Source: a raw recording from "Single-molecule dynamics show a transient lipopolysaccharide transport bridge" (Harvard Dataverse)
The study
The authors label one subunit at a time of the LPS transport machine (LptA, B, C, D or E), which carries LPS from the inner to the outer membrane, and film it in bacteria (inferred to be live Escherichia coli) by TIRF microscopy, which lights only the cell side next to the coverslip. Some recordings track motion at 0.1 s per frame; others use slower frames to measure how long spots last.

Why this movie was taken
It is one of several untreated spot-lifetime recordings. Grey is fluorescently labelled LptB, the cytoplasmic ATPase of the inner-membrane complex; tag and dye are not stated. Cell outlines are not shown. There is no stimulus. It shows the first 150 of 400 frames, 0.50 s apart (0 to 74.8 s). The view is a spot-rich 30.7 µm square, 0.080 µm per pixel, lightly smoothed, with a static background subtracted and fixed contrast; the brightest objects saturate. Bleaching and drift are uncorrected. Spots are diffraction-limited and can also vanish by bleaching, blinking or leaving the lit zone; some may be dye stuck to the glass.

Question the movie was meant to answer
How long do individual LptB spots stay visible at one place, and do they move, appear or disappear?

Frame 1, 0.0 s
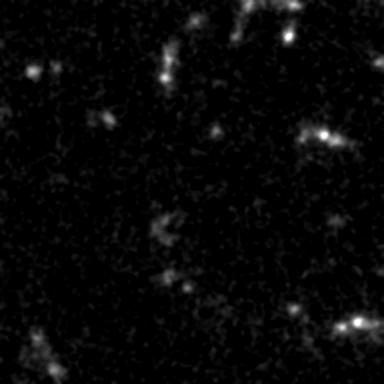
LptB is the cytoplasmic ATPase that powers LPS export. From other work, an LptB dimer sits under the membrane proteins LptF and LptG and uses ATP to pull LPS out of the inner membrane and push it onto LptC. From there LPS moves along a periplasmic bridge of LptA to LptD and LptE, which insert it into the outer leaflet of the outer membrane. A complex that joins a complete bridge is tied to both membranes and should be nearly immobile, whereas a free inner-membrane complex should diffuse. How long an LptB spot stays put could therefore report how long a bridge lasts, provided the dye outlives it.

At the start, labelled LptB is unevenly spread, as compact single spots and as elongated groups about 4 to 5 µm long, in which bright foci sit on fainter, diffuse signal. That length suits a rod-shaped E. coli cell, so each group is probably one cell or two end to end, its foci being slow or clustered complexes and its haze mobile or out-of-focus LptB. The lone spots may be sparsely labelled cells or dye on the glass. One frame cannot show motion or lifetime, and a spot cannot reveal whether its complex is bridged.

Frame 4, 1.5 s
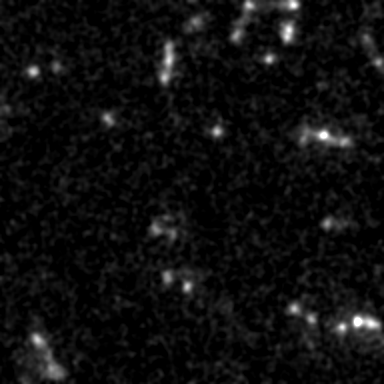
LptB is behaving as two populations, one held in place and one moving. The brightest focus in each of the two right-hand cell-sized groups stays put through 1.5 s, as do several lone spots, while the fainter signal around such foci is redrawn every half second. From other work, membrane proteins in the bacterial inner membrane diffuse at roughly 0.01 to 0.1 µm²/s [PMC3485324], so a free complex would wander about 0.15 to 0.45 µm between frames and blur. The fixed foci are therefore probably restrained, as a bridge to the outer membrane would do, although clusters or dye on the glass would look the same.

Two compact spots also appear by 1.0 s and are still there at 1.5 s, one about 1.5 µm from an existing spot, within a cell length. Each could be a mobile LptB complex being captured into a bridge, or a dye recovering from a blink, a molecule entering the lit zone or dye landing on the glass. Half a second of persistence cannot separate these.

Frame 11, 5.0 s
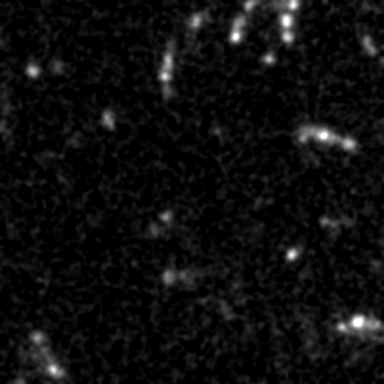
LptB molecules are switching between staying put and being lost or displaced, while the brightest foci in the right-hand cell-sized groups hold their places for the full 3.5 s. In the lower-right cell a second, equally intense LptB focus stands about 1.4 µm from the main one from 2.0 to 3.5 s, edges closer at 4.0 s and is lost by 4.5 s, so that cell gains and sheds bright LptB while its main focus stays. In the lower middle, one spot stays within about 0.2 µm until 3.5 s, but by 4.0 s a similar spot lies about 1.3 µm away, holds for half a second and is gone at 5.0 s, while its neighbour stays fixed, which argues against drift. If this is one molecule, LptB was probably released, diffused and was briefly restrained again, as a bridge breaking and reforming would predict; replacement by a second molecule is equally possible.

In the pair near the lower-right cell, one LptB spot shifts about 0.5 µm and fades by 3.0 s. Its partner stays put until 4.0 s; at 4.5 s the only spot lies about 1.4 µm away, and nothing remains at 5.0 s. The lone central spot nearly vanishes between 4.5 and 5.0 s without moving, so bleaching, blinking or release fit equally. The bright spot new at 5.0 s has no visible precursor nearby.

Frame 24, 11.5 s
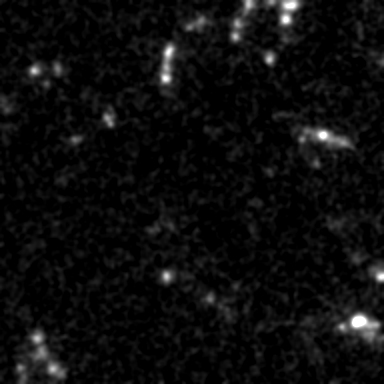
LptB residence now spans a wide range, from about a second to longer than the 11.5 s watched. The bright spot that appeared at 5.0 s stays fixed through 9.5 s and is gone at 10.0 s, a visible dwell of about 5 s. The steadiness and sudden loss suit one held molecule that is then released or bleached. The bright spot at the right edge by 10.5 s is about 7 µm away, too far for diffusion in a second, so it is a separate arrival. In the lower middle, the signal at one occupied site about doubles at 9.0 s without moving and stays raised, so a second labelled LptB probably joined the first there, or a dark dye recovered.

The lone central spot regains brightness in place by 5.5 s, after a single dark frame, fades at 8.0 s and is gone from 8.5 s. Its earlier dimming was therefore not permanent bleaching of a single dye; it was probably a blink or rebinding at one site, and such gaps would shorten measured lifetimes. In the middle-right cell, the end focus disappears by 6.0 s, flashes at 6.5 s, stands out again from 8.5 to 9.5 s and is lost by 10.5 s, while the central focus persists. LptB there is probably exchanging around a stable complex or cluster.

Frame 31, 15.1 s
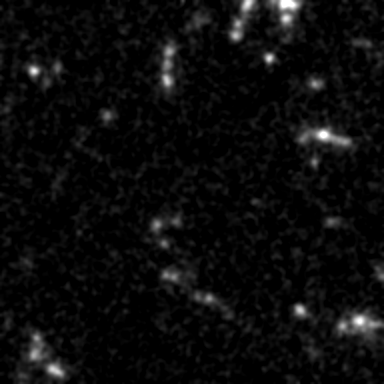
LptB is being lost in parts from its brightest cluster, while single spots elsewhere keep turning over. The main focus of the lower-right cell stays in place but drops between 13.6 and 14.6 s to a dimmer, persistent focus. It therefore probably holds several labelled LptB molecules, some of which bleached or left, so its long life is not one molecule's dwell. The middle-right cell's central focus still holds after 15.1 s.

The right-edge spot keeps its position until 14.6 s and is mostly gone at 15.1 s, a dwell of about 4 to 5 s, much like the earlier arrival at 5.0 s. A new spot near the lower-right cell holds from 13.1 to 14.1 s, within about 0.3 µm of where one of the earlier pair sat until 4.0 s, then dims and brightens about 0.4 µm away while the cell's main focus stays fixed. Brief release and recapture could explain this, as could a second molecule.

In the lower middle, the spot that had doubled at 9.0 s falls back at 15.1 s to about its earlier brightness and looks spread out. Losing one of two labelled LptB molecules, by bleaching or release, fits best; renewed mobility or a neighbour beside it could add to the spread.

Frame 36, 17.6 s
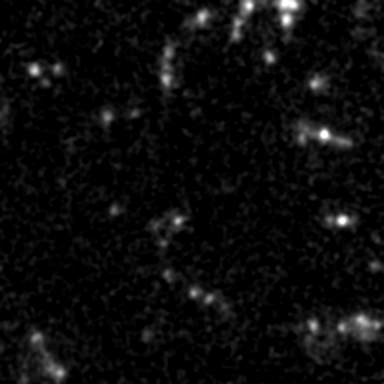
LptB is showing both slow movement and apparent arrest. Near the lower-right cell, the spot whose 0.3 µm shift I tentatively read as release and recapture keeps moving, about 1.6 µm from 15.1 to 17.6 s. It dims and blurs on the way while the middle-right cell's focus stays fixed, so drift is not responsible. If this is one molecule, its steps of roughly 0.15 to 0.6 µm per half second fit a free inner-membrane complex better than one held by a bridge.

In the small group between the two right-hand cells, LptB goes the other way: broad, faint signal persists until 16.6 s, then sharpens into a bright fixed spot by 17.1 to 17.6 s. This is the best capture candidate so far, with mobile signal visible first. Because the spot also brightens strongly, a second molecule or a dye recovering from a blink could contribute.

The lower-right cell's main focus weakens further after 15.6 s, again suggesting loss or bleaching of LptB from a cluster.

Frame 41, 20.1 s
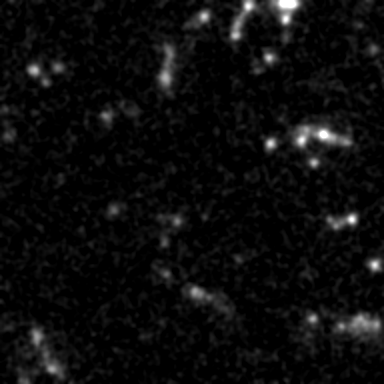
LptB appears to pass through brief stops rather than one lasting capture. In the small group between the two right-hand cells, the spot I called the best capture candidate stays sharp only until 17.6 s. It smears at 18.1 s, then sharpens again by 18.6 s about 0.8 µm away and stays there through 20.1 s. If it is one molecule, this fits release, diffusion and renewed restraint within one cell, although loss of one molecule and arrival of another would look alike. The middle-right cell's central focus stays fixed throughout, so drift cannot explain the shift.

Other LptB spots become fixed at the same moment. Beside the middle-right cell a lone spot appears at 18.6 s with no precursor and holds. Near the right edge, about 1.2 µm from the spot lost at 15.1 s, faint signal sharpens at 18.6 s into a bright spot that stays, another capture candidate. The spot that had travelled beside the lower-right cell almost disappears at 18.1 s, is bright again at 19.1 s about 0.4 µm back and dims by 20.1 s, which suits a brief stop or a blink. The spot just above the middle-right cell fades in place and is gone by 20.1 s, so bleaching and release remain indistinguishable.

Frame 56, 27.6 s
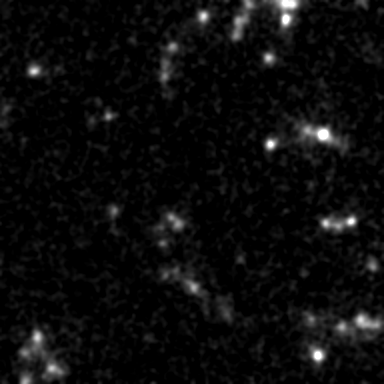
LptB can be held for many seconds in one part of a cell while neighbouring molecules turn over within about a second. In the small group between the two right-hand cells, the focus that sharpened by 18.6 s stays within about 0.1 µm through 27.6 s despite dimming near 26 s. My earlier "brief stops" description therefore no longer fits: this second stop lasts at least 9 s, as bridge-held LptB might, though successive molecules at one site could produce it.

In the lower-right cell, the weakened main focus brightens again from about 22.6 s, becomes intense and elongated by 24.1 s and has largely dispersed by 25.6 s, while the cell's end focus stays fixed. Several molecules probably overlapped briefly, or a bright one passed through the lit zone; either way the earlier weakening was not all permanent bleaching.

The second right-edge spot, fixed since 18.6 s, fades by 23.6 s, recovers in place from 25.1 to 27.1 s and dims again at 27.6 s, so its loss need not mean release. The bright spot below the lower-right cell at 27.6 s has no visible precursor, so capture cannot be inferred.

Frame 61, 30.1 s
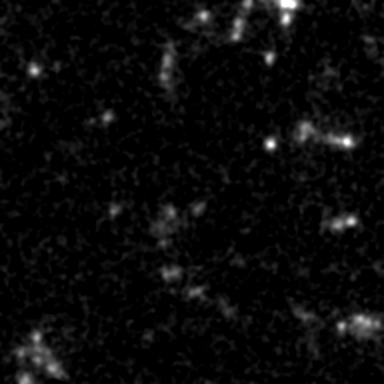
LptB has been lost from one of its longest-held sites, the central focus of the middle-right cell. That focus, recorded at this place since the start, stays bright and fixed through 28.6 s, dims at 29.1 s and is gone at 29.6 s, leaving diffuse signal along the cell. The dimmer frame suggests either more than one labelled LptB lost in succession or one loss partway through an exposure, so the roughly 29 s need not be one molecule's dwell. The end focus, about 1.6 µm away, flashes at 28.6 s while the central one is still bright, and returns at 30.1 s. It is therefore unlikely to be simply the central molecule relocated.

The spot below the lower-right cell holds from 27.6 to 29.1 s, then gives way at 29.6 s to a faint streak there and toward the cell. This fits release of LptB into diffusion better than plain bleaching, although dim neighbouring signal was already present. In the small group between the two right-hand cells, LptB leaves one end by 28.6 s, while the opposite end focus stays fixed.

Other LptB sites occupied since the start, including the lower-right cell's end focus and two isolated spots, are still held.

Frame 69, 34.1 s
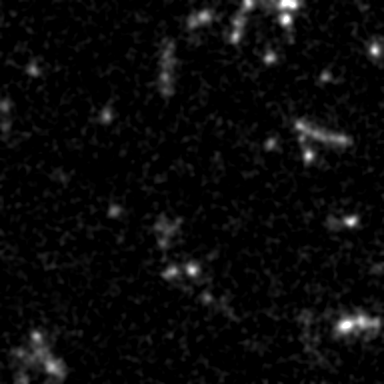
LptB in the middle-right cell has shifted toward the mobile state, while elsewhere molecules become newly fixed. That cell's end focus is strong until 30.6 s, weakens by 31.6 s and then blends into a fairly even streak about 4.5 to 5 µm long. The central focus does not return. LptB therefore still populates the cell's membrane, probably diffusing, without a dominant held site.

Just below that cell, a faint spot at 32.6 s is followed by a brighter one about 0.7 µm away, fixed from 33.6 to 34.1 s. This fits diffusion then capture, although two molecules could explain it. In the lower middle, an LptB spot appears by 31.6 s, sharpens at 32.1 s and holds for at least 2 s. In the lower-right cell, intense LptB suddenly appears beside the end focus at 34.1 s, with no comparable bright precursor.

The lone spot left of the middle-right cell drops abruptly at 32.6 s to about half its brightness and persists in place. Another isolated spot, held since the start, likewise halves near 31.6 s. Loss or bleaching of one of two labels would do this, and an LptB dimer could carry two. Meanwhile, the small group's end focus remains fixed.

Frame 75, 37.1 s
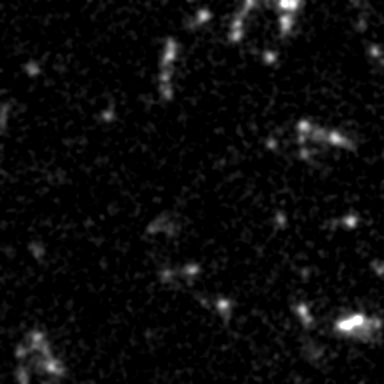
LptB is again concentrating into discrete foci within cells that had mostly diffuse signal, though most of these stops are brief. The exception is the lower-right cell, where the intense LptB that arrived beside the end focus at 34.1 s stays fixed and saturated through 37.1 s, joined by a second bright part at the main focus; several labelled molecules are probably held together there. The middle-right cell stays streak-like, with a passing bright patch at 35.1 s, until two foci about 2.6 µm apart stand out at 36.6 to 37.1 s, so its shift toward mobile LptB was temporary. The spot below it, which I read as a possible capture, fades by about 35 s, so that stop lasted only about 1 to 1.5 s.

In the lower middle, faint, elongated LptB signal keeps changing until 36.6 s, then gives a sharp spot at 37.1 s. This is a capture candidate, but with one frame of evidence. Beside the lower-right cell, haze resolves into a bright spot at 35.6 s, which blurs and lies about 0.7 µm away by 36.6 s, probably brief restraint and then release.

The small group's end focus remains fixed, so drift explains neither shift. The isolated spot that holds from 36.1 s has no visible mobile precursor.

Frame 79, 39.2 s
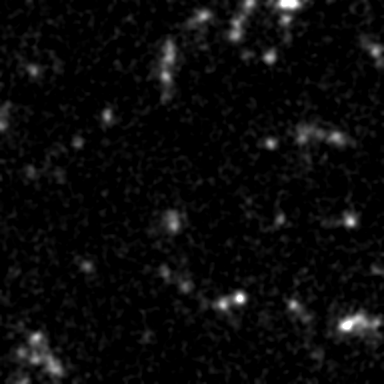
LptB is again changing between held and mobile within about a second. Of the two sharp lower-middle spots at 37.1 s, one stays fixed through 39.2 s, a stop of at least 2 s. The other reappears as a dim smear about 1.2 µm away at 37.7 s and has largely dispersed by 38.2 s, probably released LptB. A bright neighbour appears about 1.5 µm from the fixed spot at 38.7 s and holds, but with no clear precursor it may be capture, unblinking or entry into the lit zone.

In the middle-right cell, the two foci separate in fate: one spreads into haze by 37.7 s, while the other is lost at 38.2 s and returns near the same place by 39.2 s, so blinking or reoccupation could explain it. In the lower-right cell, one half of the saturated focus dims between 38.2 and 38.7 s while the other persists, supporting partial loss or bleaching of several LptB molecules. The small group's end focus remains fixed, arguing against drift.

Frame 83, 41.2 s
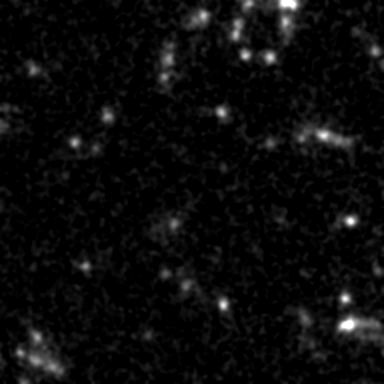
LptB has returned to the middle-right cell's central site. A focus sharpens there at 41.2 s, within about 0.15 µm of the place vacated at 29.6 s and about as bright as before, after 12 s in which the cell was mostly a streak with passing foci. Recapture at one anchored partner would do this, as would a long blink of the same molecule, although diffuse signal was present throughout.

LptB beside the lower-right cell appears to alternate between diffusion and a very short stop. Its spot smears into a faint streak at 39.7 to 40.2 s, sharpens at 40.7 s about 1.3 µm from where it began, then blurs there by 41.2 s. Release, brief restraint and renewed movement fit this, though different molecules could be involved.

In the lower-middle pair, the brighter LptB spot vanishes within one frame while its neighbour stays fixed, so bleaching and release are both possible. The small group's end focus has now held for over 22 s, with probably mobile LptB beside it. The lower-right cell's saturated focus lengthens again from 39.7 to 40.7 s, then shortens. This weakens my reading of permanent loss at 38.7 s; exchange or blinking fits better. New fixed spots, one in the open centre from 40.2 s and one above that cell from 40.7 s, lack visible mobile precursors.

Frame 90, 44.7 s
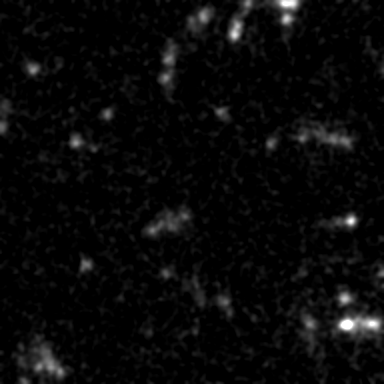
LptB in the middle-right cell has again passed from a held to a diffuse state. Its returned central focus stays within about 0.2 µm through 43.2 s and is gone at 43.7 s, leaving a streak along the cell. This second stop at the site therefore lasted about 2 s, against about 29 s for the first. Sudden loss fits release or bleaching, and existing haze hides any departing molecule.

The lower-right cell shows the reverse: while the intense focus that arrived at 34.1 s still holds, LptB signal along the cell's length gathers by 43.2 s into a second focus, about 2.3 µm from it, that persists and brightens through 44.7 s. Capture is plausible, but the final brightening and slight inward shift suggest that more than one molecule contributes.

In the central group, a faint spot in haze gives way to an uneven patch nearly 4 µm long, probably several mobile LptB molecules exploring one cell. The lower-middle spot fades over several frames rather than in one step, unlike simple single-dye bleaching. The small group's end focus has now held for 26 s, so drift explains none of this.

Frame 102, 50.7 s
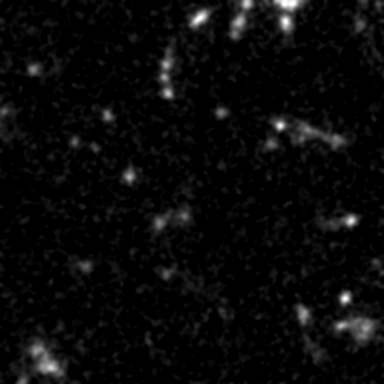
LptB in the lower-right cell breaks up its saturated focus and spreads into a more mobile pool. The intense LptB held there since 34.1 s is lost in one frame at 45.2 s, leaving an end focus about as bright as before it arrived, while a bright spot appears about 1.7 µm away, holds through 46.7 s, then fades. By 47.7 s a similar spot lies about 1.7 µm farther on, near the second focus's former site, and by 49.7 s only uneven haze remains there. One LptB assembly released and twice briefly restrained would explain this, but loss at one site and unrelated arrivals would look alike.

In the lower middle, LptB stays compact through 48.2 s, smears at 48.7 s, resharpens for a frame about 0.5 µm away and disperses by 49.7 s, which fits release better than bleaching in place. The middle-right cell stays streak-like, but brief spots stand out just beyond it, about 1.2 µm past one tip at 48.2 to 48.7 s and past the other at 50.7 s. They may be LptB in a neighbouring cell or dye on the glass rather than foci of this cell.

The small group's end focus has now held for 32 s and the spot above the lower-right cell for 10 s, so long- and short-lived restraint coexist without drift.

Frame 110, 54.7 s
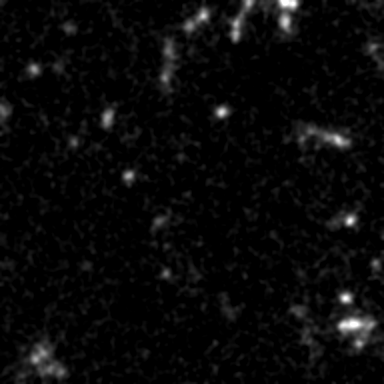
LptB in the lower-right cell is regathering from the diffuse pool left when its saturated focus broke up. A band of haze at 51.2 s gives way at 51.7 s to a bright focus nearly 2 µm inward from the dimmer end focus; by 52.2 s the bright focus lies only about 1 µm from it. It nearly saturates at 52.7 s and stays within about 0.3 µm through 54.7 s. Probably several labelled complexes are held there, with the haze as a plausible source, although unblinking would look similar. A dimmer LptB focus also returns at 53.7 s, within about 0.1 µm of the stop of 45.2 to 46.7 s, so that place is being reused.

The spot just beyond the middle-right cell's tip lasts only until 51.2 s. Toward the cell's other end LptB brightens at 51.2 s, merges into the streak, then brightens at the same place at 54.2 s, suggesting a site LptB revisits, or chance overlap of mobile molecules. The lone spot left of the cell, held since 18.6 s, goes dark from 53.2 to 54.7 s.

The small group's end focus has now held for about 36 s. Its brightening and inward lengthening at 52.7 to 53.2 s, then reversal, suggests a second LptB pausing beside it, so its brightness is not always one molecule's.

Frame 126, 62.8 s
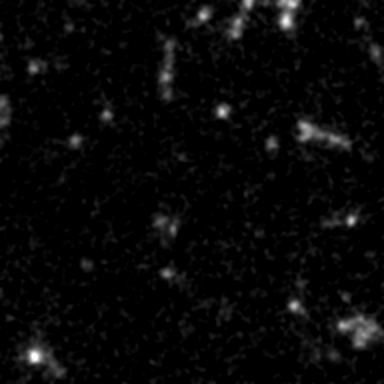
LptB has been mostly lost from the site above the lower-right cell, ending a bright stop of about 16 s. The spot is bright and fixed at 56.2 s but only a faint, fixed remnant from 57.2 s on. A drop that abrupt fits bleaching or release of one or two molecules, with no departing LptB visible, and the remnant suggests that not every label was lost. The lower-right cell's regathered focus also loosens by 56.2 s into uneven signal, so that cluster lasted only about 4 s. The lone spot left of the middle-right cell is back in place at 55.2 s after about 2 s dark, so it had blinked or its site was refilled.

The lower-left cell shows the reverse. Its patchy haze gives way at 59.2 s to a bright focus, fixed within about 0.2 µm through 62.8 s, probably several LptB complexes held together. Beside the lower-right cell, haze condenses by 58.7 s into a spot that is sharp at 60.2 s, absent at 61.2 s and back within about 0.3 µm at 62.8 s. Blinking or recapture at one site would both do this.

The middle-right cell stays streak-like, but LptB brightens at its central site again for about 2 s, peaking at 59.7 s, so that place is used a third time. The small group's end focus, now held for 44 s, argues against drift.

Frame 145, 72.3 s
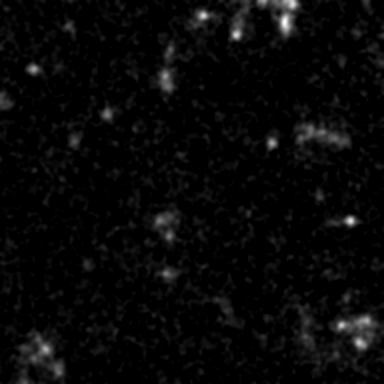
LptB in the lower-left cell has returned from a cluster to a mobile pool. Its bright focus is gone by 63.8 s, leaving patchy haze over the same cell and a much dimmer focus in the same place until about 70.3 s, which fits release better than bleaching of every molecule. At 70.8 s the brighter focus lies about 1 µm away, possibly partial recapture.

Beside the lower-right cell, LptB keeps switching. The spot is absent at 64.3 and 65.8 s, is compact again from 67.3 to 70.8 s within about 1 µm of its old place, then becomes a faint streak by 72.3 s. That looks like release, although several molecules may contribute. Within that cell, the site reoccupied at 53.7 s is still held, and flares to saturation from 67.8 to 68.8 s as if more LptB paused beside it.

Other LptB spots are lost without visible movement: one beyond and below the middle-right cell's end, fixed from 64.8 to 71.3 s, and the isolated central one first seen at 40.2 s, lost at 70.8 s after about 30 s with one 1.5 s gap. Neither loss separates release from bleaching. The middle-right cell's foci are brief, including one at its central site at 68.8 to 69.3 s, and its streak ends dimmer, perhaps through bleaching. The small group's end focus has now held for about 54 s, so long restraint persists beside rapid turnover.

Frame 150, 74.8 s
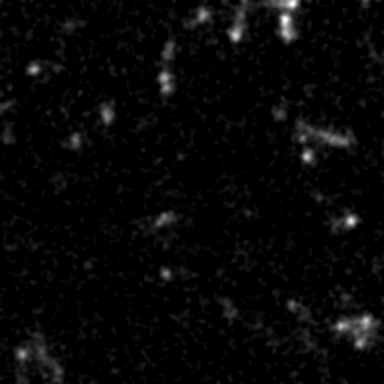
LptB has been captured, or has reappeared, at a site beside the middle-right cell just as a neighbouring site empties. Below that cell's near end, a faint spot appears at 73.3 s, is bright by 73.8 s and stays within about 0.2 µm through 74.8 s, at the place of the brief stop at 34.1 s. Arrest partway through an exposure would give that rise, but no approaching molecule is visible, so unblinking is possible. The lone spot to its left, present since 18.6 s apart from short dark gaps, dims in place at 73.3 s and is gone by 73.8 s. Both are visible at 73.3 s, about 3 µm apart, so one did not become the other.

The lower-left cell's focus disperses by 73.8 s and another stands out nearly 2 µm away by 74.8 s, so the recapture I suggested was brief.

The small group's end focus has held for 56 s and outlasts the recording. The lower-right cell's end focus and two isolated spots have been visible since the first frame. LptB dwells here thus span under a second to at least 75 s, but bleaching, multiple occupancy and possible dye on the glass keep these from being bridge lifetimes.

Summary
LptB is the ATPase that, in other work, drives LPS from the inner membrane into an LptA bridge to the outer membrane [PMC9972910]. A bridged complex should be held in place, while an unbridged one should diffuse. With no stimulus, LptB showed both behaviours throughout, often in the same cell. In the middle-right cell, a central focus held from 0 to about 29 s, gave way to a diffuse streak by 34.1 s, and returned to the same place at 41.2 to 43.2 s and briefly near 59.7 s. In the small group between the two right-hand cells, LptB sharpened at 17.1 s, shifted about 0.8 µm by 18.6 s, and held to the end at 74.8 s. The lower-right cell gathered and dispersed clusters: intense LptB arrived beside its end focus at 34.1 s, held until 44.7 s and left in one frame, and another cluster lasted from 52.2 to about 56 s. Other LptB spots came and went within seconds. The number of visible spots hardly changed, but the summed bright signal fell by about 37% between the first and last 7 s. It also falls in other untreated recordings of LptB and LptA, so bleaching is the likely cause. The overall pattern was continual exchange, probably between restrained and mobile inner-membrane complexes. Whether the restrained ones were bridged was not tested.

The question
Partly answered. LptB spots stay at one place from under 1 s to at least 75 s: about 5 s for the arrival first seen at 5.0 s, about 16 s for the bright phase of the spot above the lower-right cell (from 40.7 s), about 29 s for the middle-right focus, 56 s, cut off by the recording's end, for the small group, and the whole recording for two isolated spots, which may be dye on the glass. About half of all detected appearances last a single frame. Spots appear, disappear and apparently move, as from 15.1 to 17.6 s and 37.1 to 38.2 s; drift over the whole recording is only about 0.1 µm. Two long-lived isolated spots lost about half their brightness in one step near 31.6 and 32.6 s, so some spots probably carry two labels. Single-molecule lifetimes and bridge lifetimes remain unresolved, because bleaching, blinking, crowding and several labels per spot could each end, interrupt or prolong a dwell.

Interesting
First, LptB comes back to the same places. The middle-right central site refilled after 12 s empty, the site just below that cell was held at 34.1 and again at 74.8 s, and a site in the lower-right cell was held at 45.2 s and again from 53.7 s, each within about 0.15 µm. Of newly held spots, 86 of 200 landed within 0.2 µm of a site vacated at least 3 s earlier, against about 56 expected from the positions of brief spots nearby. LptB may reuse capture sites, perhaps an anchored LptD, although long blinks of one dye would look the same. Confidence is moderate for the pattern, low for the cause; two-colour imaging with LptD and a cell outline would test it.

Second, LptB gathers into very bright foci that disperse within seconds, as in the lower-right and lower-left cells. This could be transient clustering of transport complexes or chance overlap. Confidence is moderate for the pattern, low for the cause. Compare sparse labelling, simulated diffusion and an ATPase-dead LptB.

Third, some persistent foci sit at apparent cell ends: the small group's focus, and the lower-right cell's end focus, present from the first frame to the last. They could be stable bridges or polar aggregates. Confidence is low without outlines. Image membranes and an aggregate marker, and deplete LptA, which should free bridged LptB but not aggregates.

